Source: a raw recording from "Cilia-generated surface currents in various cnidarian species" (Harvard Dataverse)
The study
Live cnidarians of many groups (corals, anemones, corallimorpharians, zoanthids, octocorals, hydrozoans, jellyfish and others) were filmed with fluorescent tracer beads to look for water movement along the body surface and compare species. There are usually three specimens or colonies per species; no treatments or controls are recorded.

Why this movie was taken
It records specimen #3 of the sea anemone Anemonia viridis, a solitary polyp with tentacles around an oral disc. A concentrated suspension of 63-75 µm beads was applied; when is not recorded. This is magnified colour video under red fluorescence lighting. Beads are bright dots, clumps or clouds, or discs when out of focus; glow enlarges them. Tissue tint depends on lighting; no tissue stain is recorded and cilia are not labelled. The round black border is the edge of the optics. Orientation and µm/pixel are unknown. The excerpt has 300 frames, 0.1668 s apart (one in 5 kept), from 39.0 to 88.9 s of a 214 s video, chosen for a steady view; dark margins cropped, contrast unchanged. Beads can also move by sinking, leftover flow or the animal's own movements, and can stick in mucus; whole-view shifts or focus changes can come from the camera.

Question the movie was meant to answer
Do beads move relative to the animal's surface, and if so where, in which direction, and can ciliary flow be told apart from other causes?

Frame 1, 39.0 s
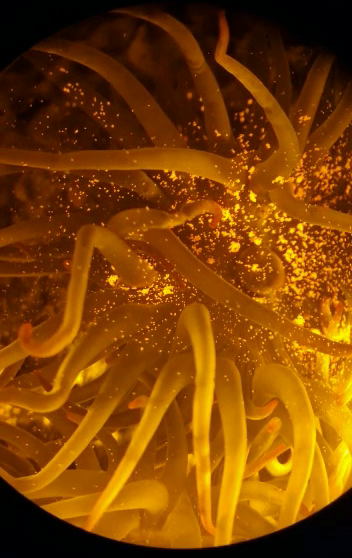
This *Anemonia viridis* polyp is relaxed and feeding-ready, with its long, thin-walled tentacles extended from around the oral disc. Each tentacle is a hollow tube of epidermis, mesoglea and gastrodermis, held out by seawater in the gut cavity and bent by epithelial muscle working against that pressure; several are sharply curved, but none is withdrawn into a contracted stump. The differently tinted tips fit the pigmented tips known in this species. In sea anemones generally, the epidermis carries stinging cells, mucus-secreting cells and cilia, and beating cilia can carry mucus and trapped particles across the disc or out along the tentacles toward their tips, either cleaning the surface or helping deliver food. Gastrodermal algae supply much of this species' nutrition.

The experiment asks whether that epidermis drives water or mucus along itself. Beads already lie densely over the disc and among the inner tentacle bases, many in clumps that are probably bound by mucus or were applied that way, while the outer tentacle shafts carry only scattered single beads. That unevenness may simply record where the suspension landed. A single frame shows no transport, so ciliary flow must be judged from beads moving relative to the tissue beneath them, apart from sinking, leftover flow and tentacle bending.

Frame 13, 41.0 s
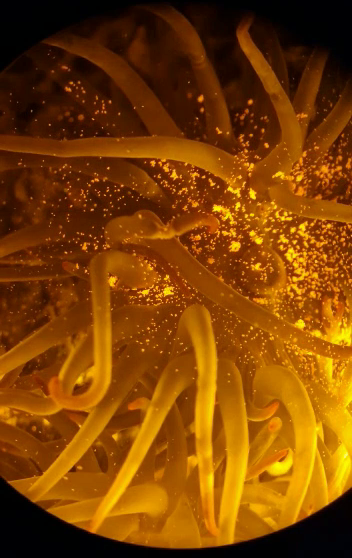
Several long tentacles swing over these two seconds while the dense part of the oral disc holds almost still. The tentacle with the hooked tip sweeps steadily inward, the long one beside the disc shifts sideways, and several upper and outer tentacles lean the same general way. The disc and shorter, thicker tentacles barely move, so this is not a camera shift. The shared direction suggests that gentle water motion is swaying these slender, pressure-filled tubes, probably alongside slow muscular bending. The tentacle arched over the disc behaves differently: its narrow waist tightens and its basal part bulges, fitting local muscle contraction that displaces the fluid inside, although twisting could look similar.

Beads behave in two ways. Those on the dense disc keep their arrangement, probably settled or held in mucus. In the sparse field beyond the disc, about two beads in five travel past fixed tissue and resting neighbours, most of them toward the disc, at roughly a fifth of a tentacle width per second. These are probably in the water between the tentacles; sinking, leftover flow or a weak ciliary current could each carry them inward.

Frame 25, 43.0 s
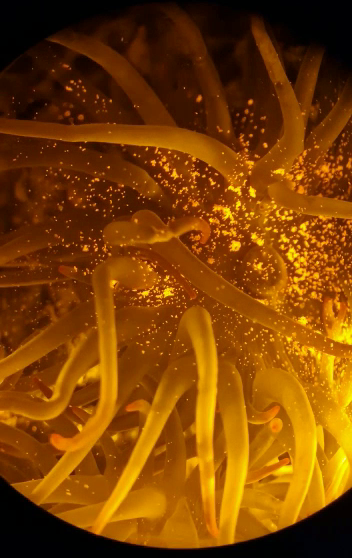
The tentacles keep reshaping themselves one by one, which points more to muscle than my earlier emphasis on water sway. The hooked tentacle progressively opens its bend: its pigmented tip swings outward and down while its bent base stays put and the nearby drooping tentacles barely move. Longitudinal epidermal muscle on the inside of the curve is probably relaxing, letting internal fluid pressure straighten the tube, although rotation toward the viewer could look similar. Meanwhile the tentacle pinched over the disc keeps its waist and curls its tip further downward, and the long horizontal one lifts gradually. Gentle water motion may still contribute.

The clumps on the disc and among the tentacle bases keep their arrangement, so they are probably settled or mucus-held. Below the lifting tentacle, many single beads still drift toward the disc at about a fifth of a tentacle width per second, passing neighbours that rest. The lifting tentacle moves the other way, so it is not dragging them along. Directed movement relative to the tissue is therefore present, but its height above any ciliated surface is unknown and its cause is open.

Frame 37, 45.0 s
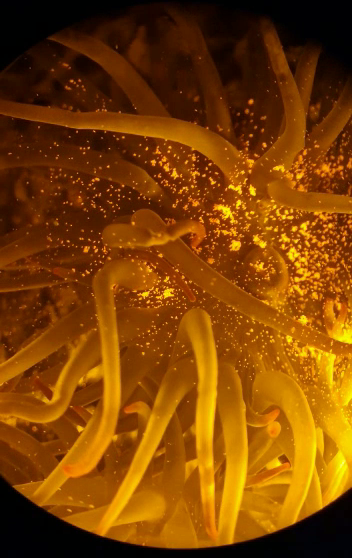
The tentacles keep moving independently, as expected when each tube's own muscle acts against its fluid pressure. The hooked tentacle extends further, its pigmented tip travelling down with gradually smaller steps while the upper bend stays put, so the muscle on that side is probably still relaxing. The long horizontal tentacle rises smoothly, pivoting near its base, and an upper tentacle leans sideways. The pinched tentacle keeps its waist with little further curling, so that constriction is now being held rather than deepened.

The rising tentacle slides across blurred beads near its upper edge without carrying them, so those beads lie on something deeper. Disc clumps hold their pattern, again consistent with settled or mucus-bound particles. The sparse field is a mixture: some beads rest, while about as many drift steadily past them toward the disc. At the same time, beads among the outer tentacles on the far side of the disc show only a weak tendency to move away from it. Simple sinking should give suspended beads one shared direction, so slow water circulation among the tentacles probably contributes, with its driver unknown.

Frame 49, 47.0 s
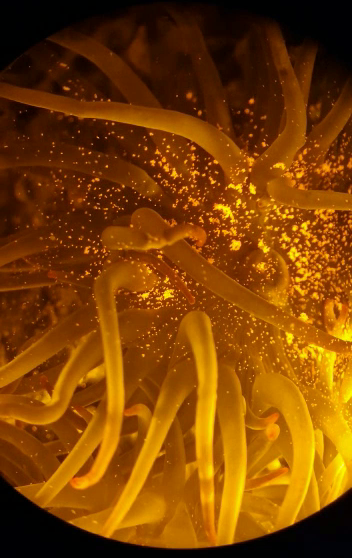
The tentacles keep reposing slowly and independently. The long horizontal tentacle rises steadily without an obvious twitch, its outer part moving most and its base almost fixed. This fits a gradual shift in longitudinal muscle tone against internal fluid pressure, though a weak current could assist. The formerly hooked tentacle is still changing: its distal limb swings beneath the shaft and its tip creeps further down. The pinched tentacle holds its waist, favouring sustained local contraction or a persistent twist over a passing contraction wave.

As the horizontal tentacle lifts, blurred beads come into view along its lower edge, probably hidden behind it rather than newly delivered. The disc itself is not quite still: toward the drooping tentacles, its margin has slid outward by about a third of a tentacle width since the start, carrying its beads with it while they keep their spacing. That movement belongs to the tissue, as the margin slowly relaxes or tilts. In the sparse field, by contrast, single beads continue to drift toward the disc past resting ones, so they move relative to the animal. Nothing shows whether cilia, leftover flow or sinking moves them.

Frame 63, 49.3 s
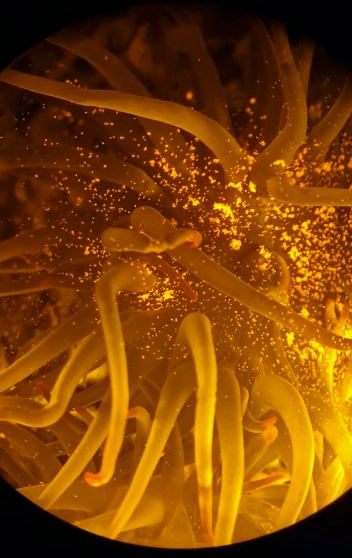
The tentacles go on reposing one at a time, and the formerly hooked one has changed course. Its downward creep stops. Its free distal part then swings sideways toward the neighbouring drooping tentacles, while its upper bend stays fixed and the pigmented tip turns slightly upward. Most of the tip's displacement comes late in the interval, and the neighbours scarcely move. This probably reflects muscle tone shifting to another side of the tube rather than the simple relaxation I proposed earlier, though local water motion could still push such a slender limb.

The long horizontal tentacle keeps lifting at its outer end about a nearly fixed base, approaching the blurred beads above it without displacing them. The pinched tentacle still holds its waist.

The bead clumps on the disc keep their spacing and still look settled or mucus-held. In the sparse field, single beads continue toward the disc past resting neighbours, a little more slowly than before. Over the upper tentacles, about half of the drifting beads now move outward, away from the disc, while a third move inward. Different parts of the crown therefore see different water movement.

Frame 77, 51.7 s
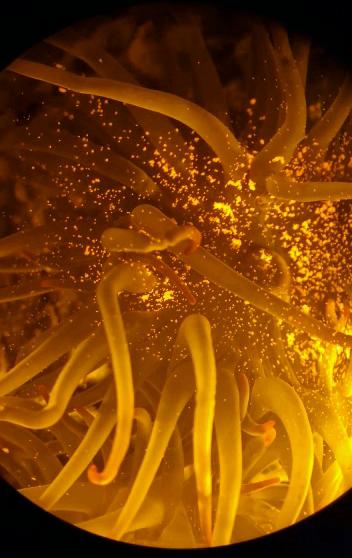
A shared water current now begins to show above the tentacles, which themselves keep flexing independently. Over the upper tentacles, two thirds of the drifting beads head the same way, slanting outward from the disc, and they move faster than before. In the sparse field, most drifting beads still creep toward the disc, but where the dimmer, deeper tentacle swings its outer part upward, several move away and others inward. Such opposed paths in neighbouring places fit circulating water at different depths better than sinking alone.

The long horizontal tentacle lifts its outer part across a blurred bead clump, which is hidden partway through and reappears along its lower edge. The clump therefore lies behind that tentacle and is not stuck to it.

The pinched tentacle keeps its waist while its pigmented tip curls further down, mostly early on. The formerly hooked tentacle shifts its shaft slightly sideways and turns its tip upward, consistent with muscle shortening on one side. Near the right-hand drooping tentacles, another pigmented tip comes into view. Disc clumps hold their pattern.

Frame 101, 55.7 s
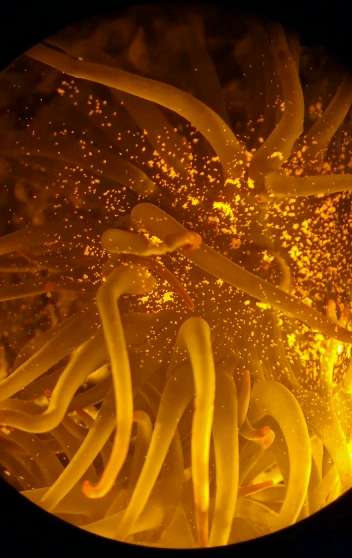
The current above the polyp strengthens: over the upper tentacles, about 70% of drifting beads now travel outward from the disc, and a growing number cross the disc itself in the same slanting direction, past clumps that do not move. Farther out, beads in the sparse field still creep the opposite way, toward the disc, at about a sixth of a tentacle width per second. This inward creep preceded the outward current, so it is not simply that current's return flow; sinking between the tentacles, older leftover flow or weak ciliary currents remain possible.

The formerly hooked tentacle lengthens: its pigmented tip creeps downward in small, even steps but keeps its upturned hook, so the shaft is probably relaxing and extending while the tip muscle stays shortened on one side. The pinched tentacle draws its tip up slightly toward the persistent waist. The long horizontal tentacle continues to lift at its outer end, fully clearing the blurred, unmoved clump below it. The tentacle lying across the disc shifts slightly and exposes a bright clump beside its lower edge, probably hidden there before.

The disc margin nearest the drooping tentacles has slid outward by more than half a tentacle width since the start, carrying beads and tentacle bases together.

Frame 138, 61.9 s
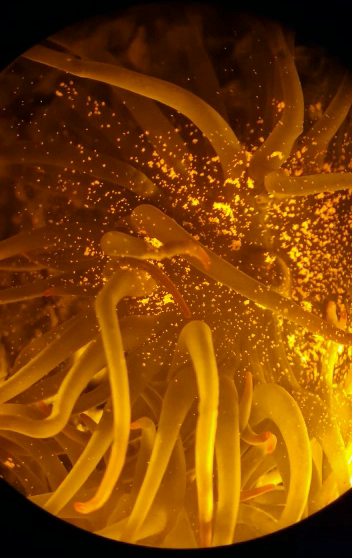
The pinched tentacle now releases its tip, the fastest tentacle change in this interval. The pigmented tip stays tucked as a blunt knob for about five seconds, then unfurls within the last second and points down across the neighbouring tentacle. The longitudinal muscle holding the curl probably relaxed and let internal pressure push the tip out, though an active bend the other way could look the same. The narrow region persists, so tip and waist seem to be controlled separately.

By contrast, the formerly hooked tentacle changes slowly: its tip creeps down and outward at a nearly even pace while the hook opens, so the sustained tip shortening is easing. The long horizontal tentacle has almost stopped rising. The tentacle across the disc dips slightly, partly covering the clump exposed earlier along its lower edge.

The water current is now plain. Single beads stream across the disc and on over the upper tentacles, mostly in one shared direction, at about a fifth to a quarter of a tentacle width per second. The clumps beneath them do not move. The beads run straight over tentacles that point other ways, so they probably ride in the water above the animal rather than along its surface.

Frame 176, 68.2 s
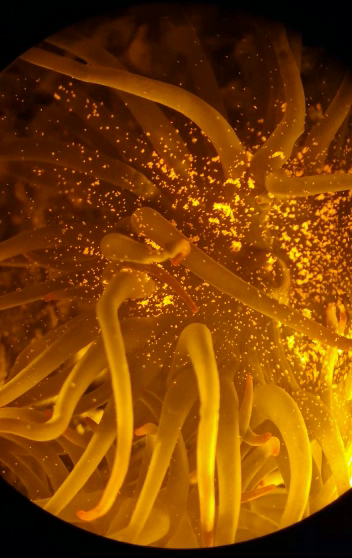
The current over the polyp becomes its clearest so far. Beads stream across the disc, then fan outward over the long raised tentacle and its upper neighbours, about 80% of them in one slanting direction, at roughly a quarter of a tentacle width per second. The stream now also reaches the disc margin beside the right-hand drooping tentacles, where most drifting beads were moving outward before and about half now go the other way. The beads cross tentacles at an angle without tracing their contours, and pass over the disc from one side to the other rather than spreading from the mouth. Both points favour bulk water flow over cilia-driven transport along the surface, although cilia could add to it. The bead clumps below stay in place.

Among the outer tentacles beyond the hooked one, an out-of-focus clump and a blurred particle drift differently, slowly around the edge of the crown, so the current does not reach everywhere or there is an eddy.

The pinched tentacle curls its tip back up, shortening most in the first second and then more slowly until it is again a blunt pigmented knob beside the unchanged waist. This fits repeated changes in local muscle tone. The formerly hooked tentacle nearly stops.

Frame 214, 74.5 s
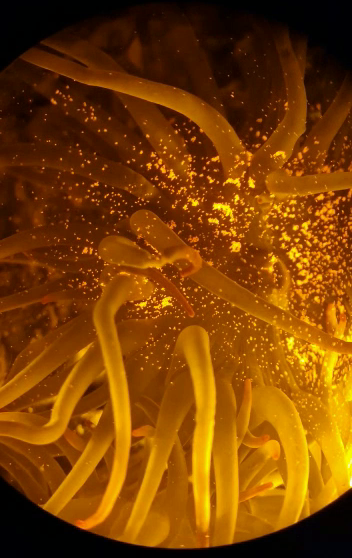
The water current persists and now appears to push the tentacles. Beads keep streaming across the disc and out over the upper tentacles at about a third to a fifth of a tentacle width per second, past clumps that rest on the dense disc. The raised and drooping tentacles lean slightly together toward the side the stream is heading for, and the bead-bearing disc margin shifts with them, while the dense disc stays put. A current gently bending the crown explains this better than separate muscle actions.

The pinched tentacle reverses again: its pigmented tip pushes out of the blunt knob across the neighbouring tentacle, then curls back beneath itself into a hook, while the waist persists. Most of this comes after about 71 s. Local longitudinal muscle probably relaxes first, letting internal pressure extend the tip, and one side then shortens. This strengthens the case for repeated, separate control of tip and waist.

Among the outer tentacles, a deeper pigmented tip swings in within about two seconds, then partly swings back. It temporarily hides a blurred clump that reappears in the same place, so that clump probably rests behind it and is not drifting.

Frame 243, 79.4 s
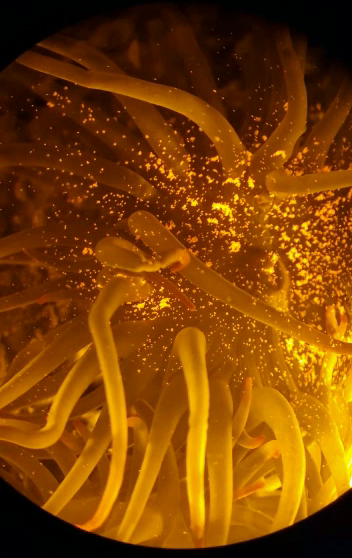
The polyp's crown goes on leaning with the current. The pinched and drooping tentacles shift the same way as the passing beads, and the disc margin below them moves with its beads, while the dense disc clumps stay put. Single beads still stream over the disc and outward across the upper tentacles, in roughly the same direction and at about the same speed as before. So the stream has lasted many seconds and is not a brief puff, although what drives it is not shown.

The pinched tentacle draws its hooked tip in again, reaching a small knob by about 76.5 s; the tip pokes out briefly near 77 s and is withdrawn by about 78 s, while the waist persists. This fits repeated local shortening of longitudinal muscle, though the timing is too irregular to call a rhythm. Behind the drooping tentacles, another pigmented tip slowly arches from a sideways bend into a rounder hook, partly exposed as the tentacle in front moves aside.

Among the outer tentacles, one blurred particle crosses a shaft obliquely toward the formerly hooked tentacle, against the general lean. It is probably suspended in deeper water that does not share the upper current.

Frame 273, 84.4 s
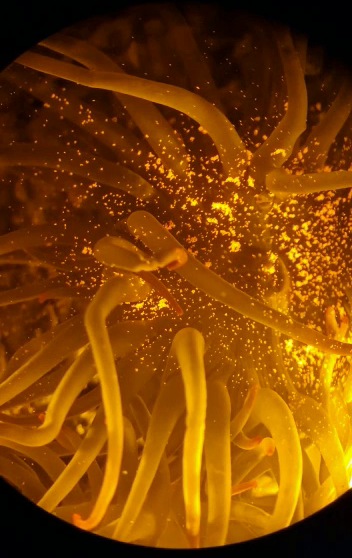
Two pigmented tips bend this time, again independently. The formerly hooked tentacle curls its tip back up into a clear hook, mostly between about 81 and 83 s, while its shaft only leans gently; longitudinal muscle on one side of the tip has probably shortened again. A slender, deeper tip beneath the pinched tentacle swings down by 83.6 s and is drawn partly back within the next second, a speed that suggests muscle more than sway, though a local eddy is possible. The pinched tentacle keeps both its waist and tucked tip.

The drooping tentacles continue leaning the same way over a still disc centre. Their shift uncovers blurred clumps behind them that then stay put, so these are exposed rather than delivered. One blurred particle emerges beside a drooping shaft and separates from it; it is therefore not stuck there, and is probably suspended.

Above them the bead stream continues across the disc and out over the upper tentacles, with more beads in it than at any earlier time. It still runs straight over shafts that lie crosswise. In the sparse field, far fewer beads now creep toward the disc. Water clearly moves relative to the animal, but the path of the beads does not point to cilia as its driver.

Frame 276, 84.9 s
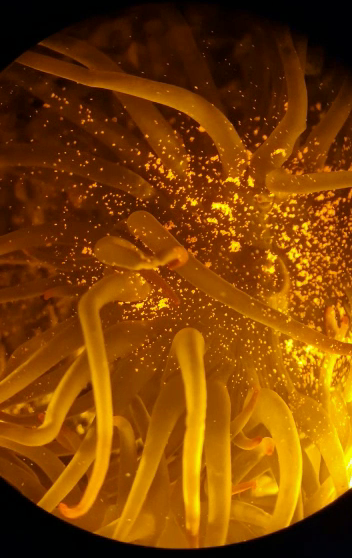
The formerly hooked tentacle swings sideways as a unit, its quickest movement for some time: the bend near its base, the shaft and the hooked tip all shift away from the central drooping tentacle, mostly by 84.7 s. The central drooping tentacle and the pinched one barely move, so longitudinal muscle shortening on one side near the base probably swings the whole tube, with the hook carried passively. A small local eddy remains possible; the broad current overhead would probably have moved the neighbours.

The slender deeper tip beneath the pinched tentacle draws in further, mainly late, continuing its earlier withdrawal.

The swing uncovers more of a deeper, arched tentacle. The blurred particle beside the shaft does not follow it but creeps slightly the other way, strengthening the view that it is suspended. Disc clumps rest, while single beads above the disc and upper tentacles move on in the same slanting stream, without any visible change as the tentacle swings. That steadiness suggests that the swing and the stream have separate causes.

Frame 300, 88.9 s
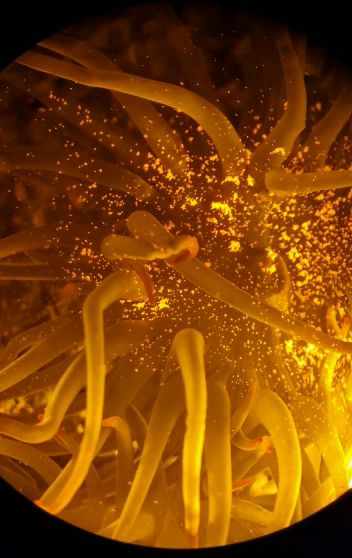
The formerly hooked tentacle keeps swinging outward, but its sideways movement is no longer that of a rigid unit. Its free end sweeps away from the central drooping tentacle, mostly before about 87 s, while its upper bend eases slightly back toward it and the clear terminal hook opens to a short upturned tip. Longitudinal muscle at the bend, shaft and tip is probably changing tone separately, although rotation could foreshorten the hook. The sweep exposes more of the arched tentacle behind, whose pigmented tip was already there.

The slender tip beneath the pinched tentacle changes most abruptly: it is pulled back to a short stub by about 85.5 s, re-extends by about 87 s, shortens and lengthens again. The pinched tentacle leans toward the disc, keeping its tip tucked; its basal bulge slims and its waist looks shallower, suggesting partial release or untwisting. Beads beside its base shift with this region by about a quarter of a tentacle width, so they are carried by tissue.

Disc clumps still rest, and the bead stream still passes above them and outward over the upper tentacles at about a quarter of a tentacle width per second. Its straight course over crosswise shafts keeps bulk water flow as the likelier cause; a ciliary share cannot be excluded.

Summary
The polyp's tentacles are fluid-filled tubes, bent as muscle works against internal pressure; in another anemone the tentacle's longitudinal muscle is epidermal (PMC4088927). Throughout 39.0-88.9 s they stay extended and repose largely independently. The hooked tentacle opens downward (41-47 s), turns its tip sideways and up (about 49-52 s), extends (55.7-61.9 s), curls again (81-83 s), then swings outward while its hook opens (84.4-88.9 s). The long horizontal tentacle lifts from about 41 to 56 s, then nearly stops. The pinched tentacle keeps a waist while its tip repeatedly withdraws and extends (about 61-79 s); the waist looks shallower by 88.9 s.

Beads fall into three groups. Clumps on the dense disc rest, probably settled or mucus-held. Beads on the disc margin near the drooping tentacles slide outward by about one tentacle width, carried with the tissue and tentacle bases. Many single beads move freely. From the start, some in the sparse field creep toward the disc; from about 50 s, a growing stream crosses the disc and passes outward over the upper tentacles. From about 70 s the crown leans with that stream.

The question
Yes, beads do move relative to the animal's surface. In the sparse field, most drifting beads go toward the disc at about a fifth of a tentacle width per second early on, then more slowly and in smaller numbers. Above the disc and upper tentacles, beads share little direction at first, but about 80% travel the same way by 62-68 s, at about a quarter to a third of a tentacle width per second, and they still do so at 88.9 s. Over the upper tentacles this is outward; over the disc it runs from one side to the other.

Ciliary flow cannot be separated from other causes. The stream runs straight over tentacles lying crosswise and does not radiate from the disc, which favours residual or bulk water flow. In a coral, vortices made by cilia were only about 0.2-0.5 mm across (PMC7200650), but height above the tissue and scale are unknown here. The inward creep could be sinking, leftover flow or weak ciliary currents. Resting clumps argue against rapid transport along the disc surface itself. In two other specimens, moving beads also lack one lasting direction.

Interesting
1. Opposite movements in one crown. Sparse-field beads creep toward the disc while others stream outward. The inward creep came first, so it is not simply a return flow. I am sure of the directions, not the cause. Filming from the side, with cilia arrested in a comparison, would show which layer each belongs to.

2. Tip and waist act separately. The pinched tentacle's tip cycles several times while its waist persists, suggesting local control of muscle along one tentacle. I am fairly sure of the shape changes, less sure of the mechanism, since twisting could mimic a waist. Side-view filming, with and without a muscle relaxant, would test this.

3. No coordinated response to the bead load. No tentacle visibly carries beads to the mouth, and none withdraws into a contracted stump, although one slender tip shortens briefly. The animal may ignore inert particles, or may have responded before the excerpt. Comparing plain and food-coated beads from the moment of application would test it.

